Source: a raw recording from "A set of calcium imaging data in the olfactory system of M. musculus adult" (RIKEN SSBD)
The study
A collection of two-photon GCaMP recordings from olfactory sensory neurons and mitral/tufted cell dendrites in living adult mice, under controlled nasal airflow and odor. Series vary airflow rate, odor, dilution, and periodic versus continuous airflow.

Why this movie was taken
It is one trial, in a tracheotomized mouse, of GCaMP3 (brighter when calcium rises) in the olfactory bulb, in mitral/tufted cells (dendrites in glomeruli, inferred). Odor: citral 1:100 (dilution from file name); artificial sniffing, one cycle per 0.6 s (inferred). Odor onset, about 55 s, is inferred from other sampled trials, not recorded; offset is not given. Both panels show the same 509 x 509 µm field, 1.99 µm per pixel. Left: fluorescence, gray. Right: blurred dF/F against the 48-53 s mean; black no change, red +30%, yellow +80%, white +150% or more (clipped), blue -25%, cyan -50%. 88 frames, 0.429 s apart, cover 39.9-77.3 s of 81 s. A 3-frame running mean smooths timing; sniffs are not resolved, flicker or banding may be aliasing, and motion and bleaching are uncorrected.

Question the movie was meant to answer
Does fluorescence in this field change around citral presentation and, if so, where, when and in which direction?

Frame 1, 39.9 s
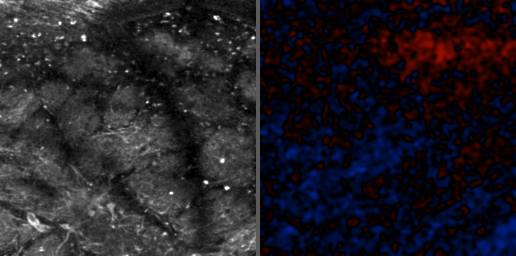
This is the input layer of the olfactory bulb, where axons from olfactory sensory neurons sharing one receptor type converge on a glomerulus and release glutamate onto mitral and tufted cell dendrites. Those dendrites, which probably carry the GCaMP3, fill rounded, finely textured glomeruli roughly 70-100 µm across; thin processes run between some of them, and dark bands are probably vessels or their shadows. Depolarization admits calcium and brightens GCaMP3, while periglomerular and short-axon interneurons can restrain the output. Because the trachea is opened, breathing is separated from nasal airflow, so artificial sniffing can set when odor reaches the epithelium. Citral should recruit only glomeruli whose receptors bind it, and the trial tests which mitral/tufted dendrites respond and in which direction.

About 15 s before the inferred onset, the dendrites are near baseline but not silent. Calcium signal is about 10% above the later reference in a band across the upper glomeruli beyond the dark strip, and a few percent below it in much of the lower field. Spontaneous or airflow-driven input could produce this, since sensory neurons in other studies respond to airflow itself [PMC13116878]. The band crosses glomerular borders along the scan rows but spares the upper-left glomerulus, which shares many of those rows, so row timing alone cannot make it. Sniff-locked activity in the more airflow-sensitive glomeruli, caught at one phase, is plausible; slight motion is a weaker rival.

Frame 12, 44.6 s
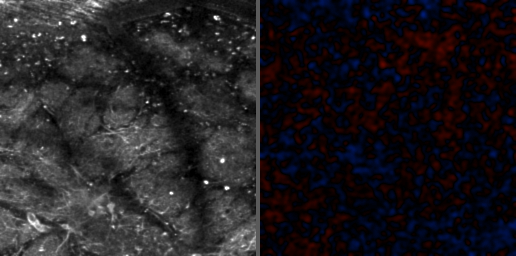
The mitral/tufted dendrites stay at rest, with no sustained calcium rise or fall in any glomerulus about 10 s before the inferred odor onset. The upper band fades within a second, then returns weakly near 41.6, 42.9 and 44.6 s. Between these, at 40.8 and 43.8 s, faint increases lie lower in the field instead.

This coming and going at roughly 1.5 s supports the earlier suspicion of aliasing: a 0.6 s sniff sampled every 0.429 s would appear to beat at about that period, with different rows catching different phases. If so, the dendrites may be receiving a small input on each sniff, probably from airflow-sensitive sensory neurons, although slight motion remains possible. The band recurs mainly around the upper glomeruli beyond the dark vessel-like strip, so their dendrites may follow airflow more strongly, but the signal is too near the flicker to establish this. A citral response would need to outlast this fluctuation and respect glomerular borders.

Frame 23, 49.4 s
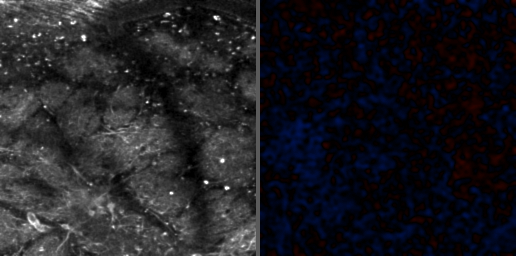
The mitral/tufted dendrites remain near rest about 5 s before the inferred citral onset, and no glomerulus develops a lasting calcium change, but a small sniff-locked input is now well supported. The weak rise around the upper glomeruli returns near 46.3 and 47.6 s and fades by 48.5 s, keeping the earlier 1.5 s rhythm expected of a 0.6 s sniff sampled every 0.429 s. Dendrites in the lower-right corner share this rhythm and flicker about as strongly, rising when the upper ones fall, as at 47.2 s. If scanning runs downward through each frame, the delay between these rows accounts for the opposition: both sites are then excited at nearly the same moment of the sniff. The swings are only about 2-3% here, but the running mean flattens such a rhythm roughly fivefold, so the true swing on each sniff is probably larger.

The dendrites at the left flank show a slight rise at 46.8 s, then a slight fall at 49.4 s. The fall spans several glomeruli and is less confined to scan rows than the upper band. A small shift in focus, the same aliasing or a brief drop in shared input could cause it; one low frame does not establish inhibition.

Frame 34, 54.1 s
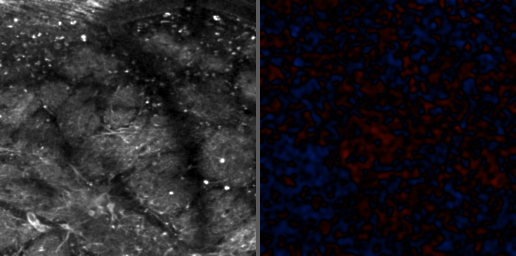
The mitral/tufted dendrites are still essentially at rest just before the inferred citral onset, and no glomerulus has a sustained calcium change. The left-flank dip at 49.4 s has largely faded by 50.2 s and gives way to a weak rise there and across the central glomeruli at 51.1 s, so lasting inhibition is unlikely. Much of this interval also defines the baseline, so its average is near zero by construction.

At 54.1 s, dendrites in the finely textured central glomeruli are slightly raised while those on the left flank are slightly low again. These opposite changes share scan rows, so row timing alone cannot explain them; glomeruli may differ in the strength or phase of their airflow-driven input, or tissue may have tilted slightly in focus. The central rise could be the earliest citral-evoked input if onset is a little earlier than inferred, but it resembles the 51.1 s fluctuation and must persist to count as a response.

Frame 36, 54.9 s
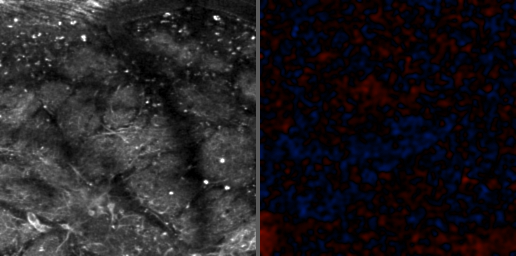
The mitral/tufted dendrites still show no established citral response, although calcium may be starting to rise at the lower edge of the field. The central glomeruli lose the slight rise of 54.1 s by 54.5 s and are slightly low at 54.9 s, so that rise was a fluctuation rather than early odor input. A weak increase now lies around the small round glomerulus just above them, as expected if airflow-driven input is caught at shifting phases; one low frame again does not show inhibition.

The lower-edge rise appears faintly at the right corner at 54.5 s, then at both lower corners at 54.9 s, strongest in the left-corner glomerulus. These dendrites could be receiving the first citral-evoked glutamate near the inferred onset. If scanning runs downward, the last rows would catch a synchronous onset first, so this order need not mean these glomeruli lead. Aliasing or an edge shift remains possible; persistence and spread within glomerular borders would favor odor input.

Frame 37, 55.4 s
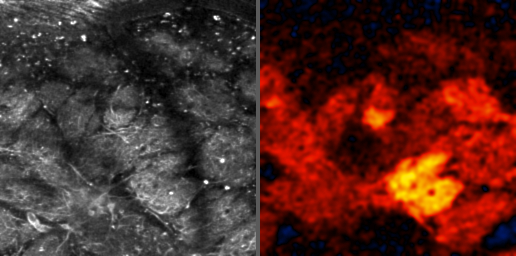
Citral input has very probably reached the bulb. Within one frame step, mitral/tufted dendrites across many glomeruli load with calcium, far beyond the earlier flicker. The large glomerulus right of centre rises most, to about +60% on average and +75% at its brightest, filling almost to its borders; bright puncta inside it change little and are probably not responsive dendrites. The lower part of the small round glomerulus follows at about +50%, with weaker rises of 20-30% in the upper-right, right, lower-right, elongated and left-flank glomeruli. A central-left patch and much of the upper and lower margins stay near baseline.

Glutamate from sensory axons probably depolarizes these dendrites, opening NMDA receptors and voltage-gated calcium channels. Graded recruitment fits receptors of differing citral affinity, although local inhibition could also shape it. Glomerular borders argue against motion or row timing alone. The running mean blurs onset and may understate the rise.

The lower-corner rise at 54.9 s has reversed to slightly below baseline, so it was probably fluctuation rather than the first citral input.

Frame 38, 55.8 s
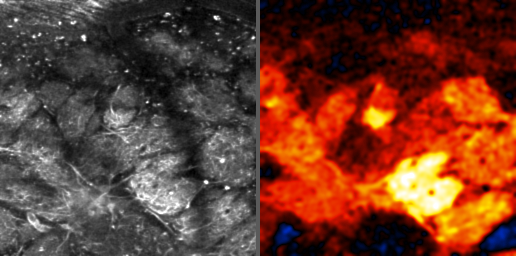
Citral drive is now established: mitral/tufted dendrites gain calcium in nearly every glomerulus that responded at 55.4 s. The large leading glomerulus averages about +115%, the lower part of the small round one about +90%, and the lower-right glomerulus goes from about +25% to +65%, with smaller gains on the left flank. The large glomerulus adds almost equal amounts in these two steps, about 60 and then 54 points. A single abrupt jump would look just like this after a three-frame running mean, so a build-up from sniff to sniff is possible but not shown.

Thin processes now stand out, one leaving the large glomerulus leftward and another skirting the weakly responding central-left patch. These are probably dendrites of activated cells, where spikes could open calcium channels. The small round glomerulus keeps a sharp internal boundary, perhaps two adjoining glomeruli with different receptors; a thick process runs from its upper border into the responsive part and brightens with it, as an apical dendrite with its tuft there would.

The lower corners slip to about -8% while neighbours rise. Suppression is possible, but adjacent averaged frames are not independent, so the fall must persist to count.

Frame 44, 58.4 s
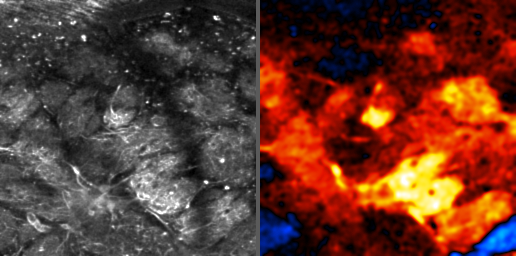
The citral response peaks and then partly relaxes, while some neighbouring glomeruli are suppressed. Calcium in the activated mitral/tufted dendrites tops out near 56.2-57.1 s, with the large glomerulus averaging about +140% and exceeding +150% in its core. Its rise is spread over only three frame steps, the span of the running mean, so the true jump may have been nearly immediate. By 58.4 s most activated glomeruli have lost a quarter to a third of their peak, but the right glomerulus drops from about +60% to +25%. Receptor adaptation, GABA-mediated reduction of glutamate release from sensory axons, or waning odor could each cause this, and the uneven loss suggests that glomeruli differ in adaptation; odor offset is unknown.

A spindle-shaped swelling on the process beside the central-left patch brightens more gradually, to about +115% at 57.1-57.5 s, and holds as neighbours fade. It is probably a tufted cell body or thick dendrite, where spike-driven calcium accumulates and clears more slowly.

Both lower-corner glomeruli fall further and level off by about 57.5 s, near -27% on the right and -18% on the left, and an upper central patch dips weakly. Bright processes inside the lower-right corner dim by about half while fixed bright puncta elsewhere hold steady, which favors loss of ongoing activity over a focus shift. Periglomerular or short-axon inhibition could do this, as could weaker sensory input: in another study, suppressed mitral/tufted glomeruli nearly always received less glutamate [PMC8059884].

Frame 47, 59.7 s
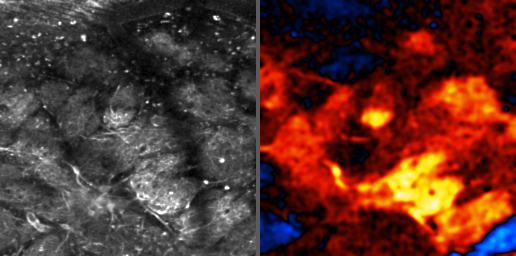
Citral drive probably persists but weakens, and most activated glomeruli fade in proportion. From 58.4 to 59.7 s the large glomerulus eases from about +94% to +75%, the lower part of the small round one from +105% to +81%, and the upper-right glomerulus from +59% to +46%, each losing roughly a fifth. Such a common factor points to a shared cause, such as adapting receptors or falling odor. Two exceptions show that glomeruli also differ: the lower-right one holds near +60%, while the right one, already fading fastest, drops to about +15%. Weak signal in the tissue between the small round and upper-right glomeruli falls too, leaving their borders clearer.

GCaMP3 itself follows falling calcium much faster than this; a study of its derivatives implies a half-time of roughly a tenth of a second in solution [PMC4630588]. This slow decline therefore suggests continuing input rather than sensor decay, although prolonged mitral/tufted firing after odor ends would also fit.

The spindle-shaped swelling dims only slightly. The lower-corner decreases persist without deepening, and the weak upper central dip reaches about -3 to -5%, consistent with sustained suppression.

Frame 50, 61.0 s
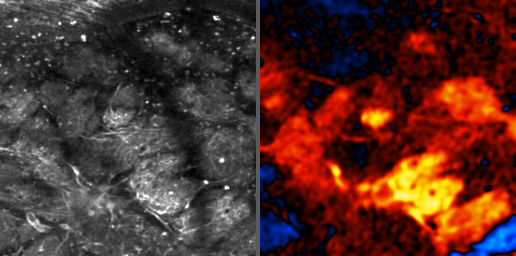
Citral-evoked calcium keeps declining slowly under a sniff-sized ripple. After a small upturn at 60.1 s, mitral/tufted dendrites in the large and upper-right glomeruli ease by 61.0 s to about +70% and +42%. The lower-right glomerulus does the opposite, dipping at 60.1 s and recovering at 60.5 s while keeping its average; a sniff-locked response caught at another phase, later in the scan or slightly shifted in time, would look like this. Diffuse signal between glomeruli drops closer to baseline, so thin processes beside the upper-right glomerulus and the border of the elongated glomerulus left of the small round one stand out. That haze is probably out-of-focus dendrites and neuropil, so its loss need not mean that lateral inhibition sharpens the map. The slow decline still favors continuing but adapting input, or lingering odor, over an abrupt end to input.

The spindle-shaped swelling now dims from about +105% to +90%, suggesting that its spike-driven calcium entry is also waning.

The shallow upper central dip and the lower-corner decreases both persist, so any suppression there continues.

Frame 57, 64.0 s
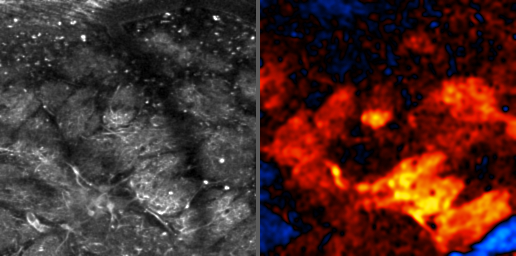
Citral-evoked activity is still waning slowly, about 9 s after the inferred onset, while one glomerulus begins to move the other way. Small upturns near 61.4-61.8 s, clearest on the left flank and in the elongated glomerulus, do not last. By 64.0 s calcium has eased in the large glomerulus to about +52%, in the lower part of the small round one to +58% and in the upper-right one to +35%, and the weak, uppermost responding glomerulus nears baseline. The lower-right glomerulus holds near +55%. Such slow, uneven loss still suggests adapting or residual input, or outlasting mitral/tufted firing.

A glomerulus at the right edge, unresponsive at citral onset, climbs from about +5% to +14%. Recruitment by repeated sniffs is possible, since glutamate input to some glomeruli grows over successive inhalations in other work [PMC8059884].

The thin processes beside the upper-right glomerulus and along the central-left patch fade as the glomerular tufts remain active, so spikes carrying calcium into them may decline before local synaptic input does. A small rounded profile, probably a juxtaglomerular cell body, stays raised where one process fades.

The lower-right corner stays near -27%, while the lower-left decrease shrinks slightly and the upper central dip fragments, so suppression may be starting to ease at those two places.

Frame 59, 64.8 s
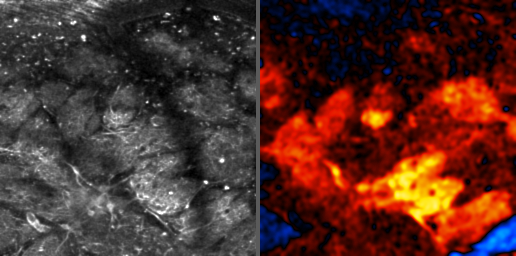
The mitral/tufted dendrites stay active about 10 s after the inferred onset, and their slow decline pauses in a small, flicker-sized upturn. By 64.8 s calcium edges up in the left-flank and elongated glomeruli and in the large one, from about +52% to +63%, and the weakly responding central-left patch drifts to just above baseline. The upper-right glomerulus turns up a frame earlier, at 64.4 s, while the lower-right one falls from about +55% to +47%. The spindle-shaped swelling barely changes.

With the upturns at 60.1 and 61.4-61.8 s, this one falls near multiples of the 1.5 s beat seen before odor, and its differing timing between glomeruli fits a beat caught at different scan rows. It is therefore probably sniff-locked input caught at a favorable phase rather than renewed citral drive. If so, sensory axons still deliver glutamate with each sniff. The swing is now larger in these responding glomeruli than before odor, so citral is probably still adding to it, although airflow contributes.

The right-edge glomerulus keeps climbing, to about +20%. The lower-right corner decrease persists and the lower-left one shrinks a little, so any suppression is largely maintained.

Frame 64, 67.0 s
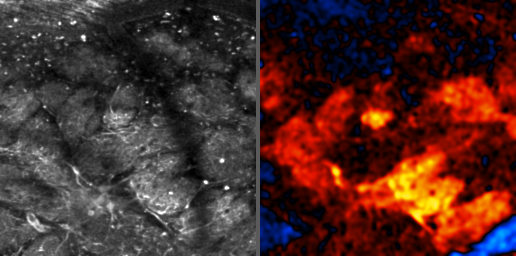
Citral-evoked calcium resumes its slow decline about 12 s after the inferred onset, while the right-edge glomerulus continues its late recruitment. The upturn at 64.8 s does not last: mitral/tufted dendrites in the large glomerulus and on the left flank ease by 65.7 s. Dendrites in the upper-right glomerulus rise slightly near 66.1 s, then ease by 67.0 s. Such small, staggered upturns fit sniff-locked input caught at different phases, riding on a waning plateau. The large glomerulus and the lower part of the small round one remain strongest, at about +55% and +65%, so their receptors or circuits probably sustain drive best, although lingering odor or outlasting firing is still possible. The right-edge glomerulus, silent at onset, now reaches about +26%, so slow facilitation or a delayed release from inhibition is acting there while its neighbours adapt.

The upper central dip has nearly gone, apart from a flicker-sized return at 67.0 s, so any inhibition there has eased. The lower-corner decreases persist, and since 58 s their sniff-locked swing has been only about a third of its pre-odor size, while the upper central glomerulus keeps its swing. That selective loss is hard to explain by focus or bleaching and supports suppression of airflow-driven activity, although the route could be less sensory release rather than inhibition of the dendrites.

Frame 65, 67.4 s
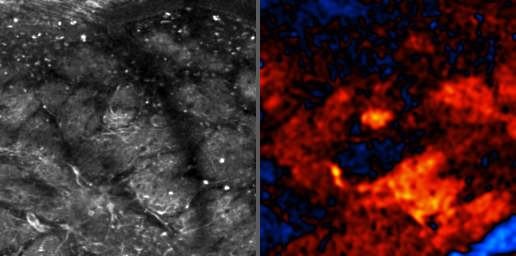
Shared drive to the mitral/tufted dendrites drops abruptly, about 12 s after the inferred citral onset. Within one frame step, calcium falls from about +54% to +35% in the large glomerulus and also in the left-flank, elongated and lower-right ones, while the weakly responding central-left patch goes from near baseline to slightly below it. The running mean may hide a sharper fall. The odor ending and sensory axons releasing less glutamate could explain this, but so could a trough in the sniff-locked beat. The bottom central margin rises instead, so different rows may be catching different sniff phases; the drop must persist to mark the end of the response.

The spindle-shaped swelling dims only from about +80% to +70%, which argues against a large focus shift and fits slower calcium clearance or continued spiking there. The lower part of the small round glomerulus also keeps most of its signal. The right-edge glomerulus continues its slow climb unaffected.

The central-left dip could be inhibition unmasked as excitation fades, or lost out-of-focus signal. Tissue between the left flank and the lower-left corner also turns slightly negative, whereas the corner's own decrease weakens; one frame cannot establish new inhibition or its release.

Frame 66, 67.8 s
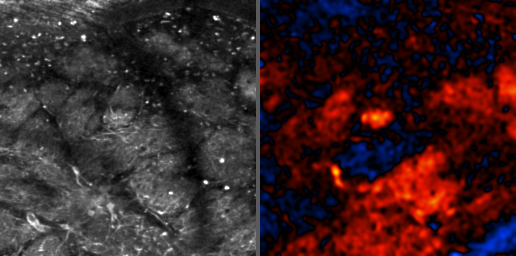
Drive to many mitral/tufted dendrites keeps falling, now for a second frame step, so the end of citral input becomes more plausible. Calcium drops to about +25% in the large glomerulus and near +6% on the left flank, and steeply in the lower-right glomerulus, from +32% to +11%. One low sample would lower the running mean once and then hold it level, so a lone sniff trough fits poorly, although two low samples are not excluded.

The loss is not universal. The lower part of the small round glomerulus holds better, perhaps through slower calcium clearance or outlasting firing, and the elongated one begins to brighten again. The right-edge glomerulus, already climbing for several seconds, steepens to about +40%, and bottom central dendrites brighten too. Release from lateral inhibition could do this; a tissue shift is less likely to begin exactly as neighbours collapse.

The lower-right corner decrease more than halves and the lower-left one almost disappears, while the central-left dip widens toward the large glomerulus. Suppression is therefore lifting in the corners while activity is still falling elsewhere, a pattern opposite to what bleaching would give.

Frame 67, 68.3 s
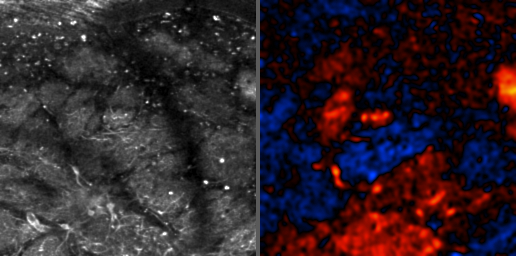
Citral-evoked input has very probably ended or collapsed, because calcium falls for a third consecutive step. The large glomerulus drops from roughly +25% to +10%, the upper-right and lower-right ones nearly reach baseline, and the left flank and right glomerulus sink below it. One low sample would give a three-frame plateau in the running mean, not a progressive fall, so a single sniff trough no longer explains this. Three steps are also what averaging makes of one sudden loss, so input may have stopped within half a second or so, and the apparent 1.3 s fall does not measure calcium clearance.

Small elongated and rounded profiles stay bright within the fading large glomerulus, as does the spindle-shaped swelling, near +46%. They are probably thick dendrites or juxtaglomerular cell bodies that clear calcium slowly.

The central-left decrease deepens and spreads along the large glomerulus's upper border, possibly as post-odor suppression. Meanwhile the right-edge glomerulus reaches about +55%, bottom central dendrites stay raised, the elongated glomerulus brightens further and an upper-left one rises. Both lower corners lose most of their decrease. Release from inhibition with rebound firing, or offset excitation, could explain these rises; fixed puncta shift less than about 1 µm sideways and keep their brightness within a few percent, so tissue movement is a weaker rival.

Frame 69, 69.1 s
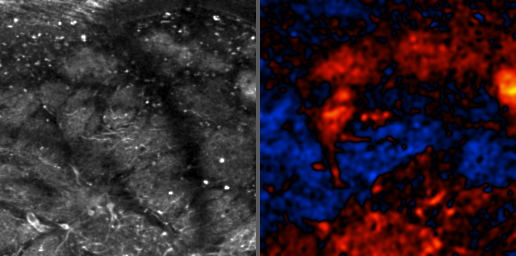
Citral-evoked excitation has now almost gone, while other glomeruli become more active than before odor. Mitral/tufted dendrites in the large glomerulus fall to near baseline, leaving raised signal mainly in a few thick profiles. The lower part of the small round glomerulus and the spindle-shaped swelling dim to about +15-20%, as expected if calcium clears late there. The elongated glomerulus does not merely outlast its neighbours: its lower half has climbed from about +16% at 67.4 s to +37%, so a fresh offset-linked drive or rebound is likely.

The upper-left glomerulus rises from +10% to +22%. It fills the place of the weak dip seen during odor, so release from inhibition with rebound firing is plausible; bleaching cannot produce a rise. The upper central glomerulus also brightens again, but citral had excited it, so a rebound does not follow suppression everywhere. The right-edge glomerulus, near +63%, was not suppressed either, and the lower-right corner moves above baseline. Returning airflow-driven input could contribute, since the earlier flicker favored the upper central glomerulus and this corner.

The central-left, left-flank and right glomeruli stay about 10% below baseline, consistent with post-odor suppression; dimming by dilated vessels is another possibility, while fixed puncta keep nearly all their brightness, which limits bleaching and focus loss.

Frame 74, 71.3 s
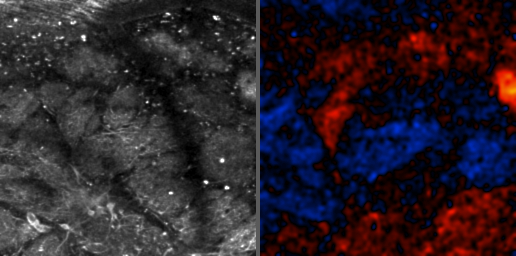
The last citral-evoked calcium clears, while a different set of mitral/tufted dendrites stays active about 4 s after the response began to collapse. Signal in the lower part of the small round glomerulus shrinks to a few fine profiles and is nearly gone by 71.3 s; the spindle-shaped swelling and thick profiles in the large glomerulus also return close to baseline, as expected if calcium clears late there. The elongated glomerulus eases from about +30% to +20% but stays raised, so its firing or input probably continues.

Among the late-rising glomeruli, the upper-left one, which had dipped weakly during odor, falls from +22% to about +12%, while the upper central one peaks near 70.4 s before easing, with a sniff-sized ripple. The right-edge glomerulus eases only to about +50%. The lower-right dendrites, which lost their citral response only two seconds earlier, and the once-suppressed corner beside them are now both raised by about 10%. This outlasts ordinary GCaMP3 decay, favoring sustained rebound, offset drive or returning airflow input; a focus shift is a weaker rival because fixed puncta keep their brightness.

The central-left, left-flank and right decreases persist without clearly deepening, consistent with lasting suppression.

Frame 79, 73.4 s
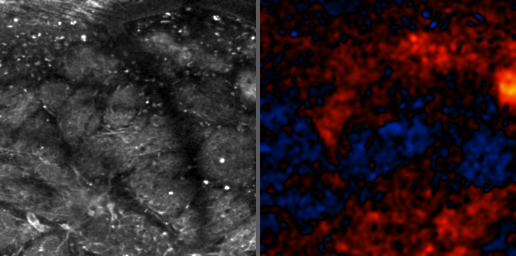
The post-odor suppression is probably beginning to lift, while the late-active glomeruli stay active about 6 s after the response began to collapse. From 72.1 s, the below-baseline signal on the left flank and in the central-left patch shrinks and breaks up, and by 73.4 s it is shallower, though still present. The right glomerulus recovers less. Bleaching cannot reverse, so it no longer suffices to explain these dips; waning GABAergic inhibition or recovering mitral/tufted excitability would fit, as would slow focus drift, since signal at the upper margin also returns toward baseline.

The right-edge glomerulus remains strongly raised, and the upper central rise broadens by 73.4 s, so sustained rebound or returning airflow-driven input remains plausible. The elongated glomerulus holds until 73.0 s, then dims slightly, within the range of flicker. The lower-right dendrites peak near 72.6 s, then ease as the extreme corner dips; one low frame does not show renewed inhibition.

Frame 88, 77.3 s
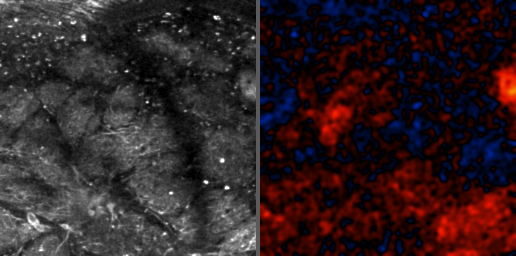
The bulb moves further toward rest, about 10 s after the citral response began to collapse, but recovery is uneven. The central-left decrease stays through 76.0 s, then becomes shallow and broken by 76.9-77.3 s. The lower-left dendrites climb from below baseline to weakly above it, while the right glomerulus stays about 5% low. Waning inhibition and returning excitability fit, though drift could contribute.

The upper central rise fades. Its near disappearance at 77.3 s coincides with brightening of the lower-right dendrites, so that last step is probably sniff-locked flicker caught at different rows. Since about 70 s the lower-right corner has regained a flicker at least as large as before odor, so its airflow-driven input has probably returned. The right-edge glomerulus declines from about +57% to +44% yet remains the most active, and the elongated one stays raised, so sustained input or firing is plausible; a lasting focus change is a weaker rival, because fixed puncta keep their brightness.

Overall, fluorescence did change: border-respecting increases in many glomeruli from about 55.4 s, decreases in the lower corners, a slow late climb at the right edge from about 61 s, collapse from 67.4 s, then glomerulus-specific rises and dips. One trial cannot establish citral specificity or inhibition.

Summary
In the bulb, sensory axons sharing one receptor type release glutamate onto mitral/tufted dendrites within a glomerulus, and local interneurons can restrain the output. GCaMP3, probably in those dendrites, reports the resulting calcium. From 39.9 to 54.9 s the dendrites stayed near rest, with weak fluctuations at the 1.5 s beat expected of aliased, sniff-locked input. At 55.4 s calcium rose across many glomeruli, unequally, as expected if receptors differ in citral affinity; averaging may have stretched an abrupt jump. It peaked near 56.2-57.1 s, at about +140% in the large glomerulus, then waned to about 67 s with sniff-locked ripple. The lower-corner glomeruli fell below baseline and lost most of that ripple; adapting input and suppression are plausible causes. A right-edge glomerulus, silent at onset, climbed slowly from about 61 s. From 67.4 s the response collapsed, probably because odor input ended, and was nearly gone by 69.1 s, with fine remnants clearing by 71.3 s. The right-edge glomerulus then surged and stayed bright, the upper-left, elongated and bottom central glomeruli rose more briefly, and several others dipped about 10%, recovering unevenly by 77.3 s.

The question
Yes: fluorescence changes around the inferred citral presentation, in both directions. Increases begin at 55.4 s and are strongest in the large glomerulus right of centre, with the lower part of the small round, upper-right, right, lower-right, elongated and left-flank glomeruli also raised; the right one fades fastest. Both lower corners fall below baseline, to about -27% and -18% by 57.5 s, and recover only as the response collapses. Collapse runs from 67.4 to 69.1 s; later rises and dips persist in part to 77.3 s. The movie answers where, when and in which direction clearly for the large increases and the lower-right decrease, but only partly for the weak changes. Odor timing is inferred, and one trial without a blank cannot prove citral specificity, nor decreases prove inhibition.

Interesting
1. The right-edge glomerulus is silent at citral onset, climbs to about +26% between 61 and 67 s, surges to +63% as its neighbours collapse, and is still near +44% at 77.3 s. Slow facilitation followed by offset excitation or release from inhibition would fit. I am sure of the rise, less of its cause; fixed puncta stay steady, so a focus shift is unlikely but not excluded. Repeated trials with a calcium-independent reference, varied odor duration and blank air would test it.

2. The lower-right corner falls during odor (-27%), and its sniff-locked flicker shrinks to about a third, then returns after the collapse, while the upper central glomerulus keeps its flicker throughout. This argues for real suppression of airflow-driven activity rather than motion or bleaching. Confidence is good for suppression, low for its route: in other work suppressed mitral/tufted glomeruli nearly always receive less glutamate [PMC8059884]. Imaging sensory terminals and dendrites together, with GABA receptors blocked locally, would help.

3. Only the lower part of the small round glomerulus responds strongly (about +134% against +40% above), with a sharp boundary (55.4-67.8 s). A thick process enters it from the upper border. It may be two adjoining glomeruli, or one with compartmentalized dendrites. The boundary is clear; its identity is uncertain. Image stacks, odor panels and receptor-tagged axons could decide.

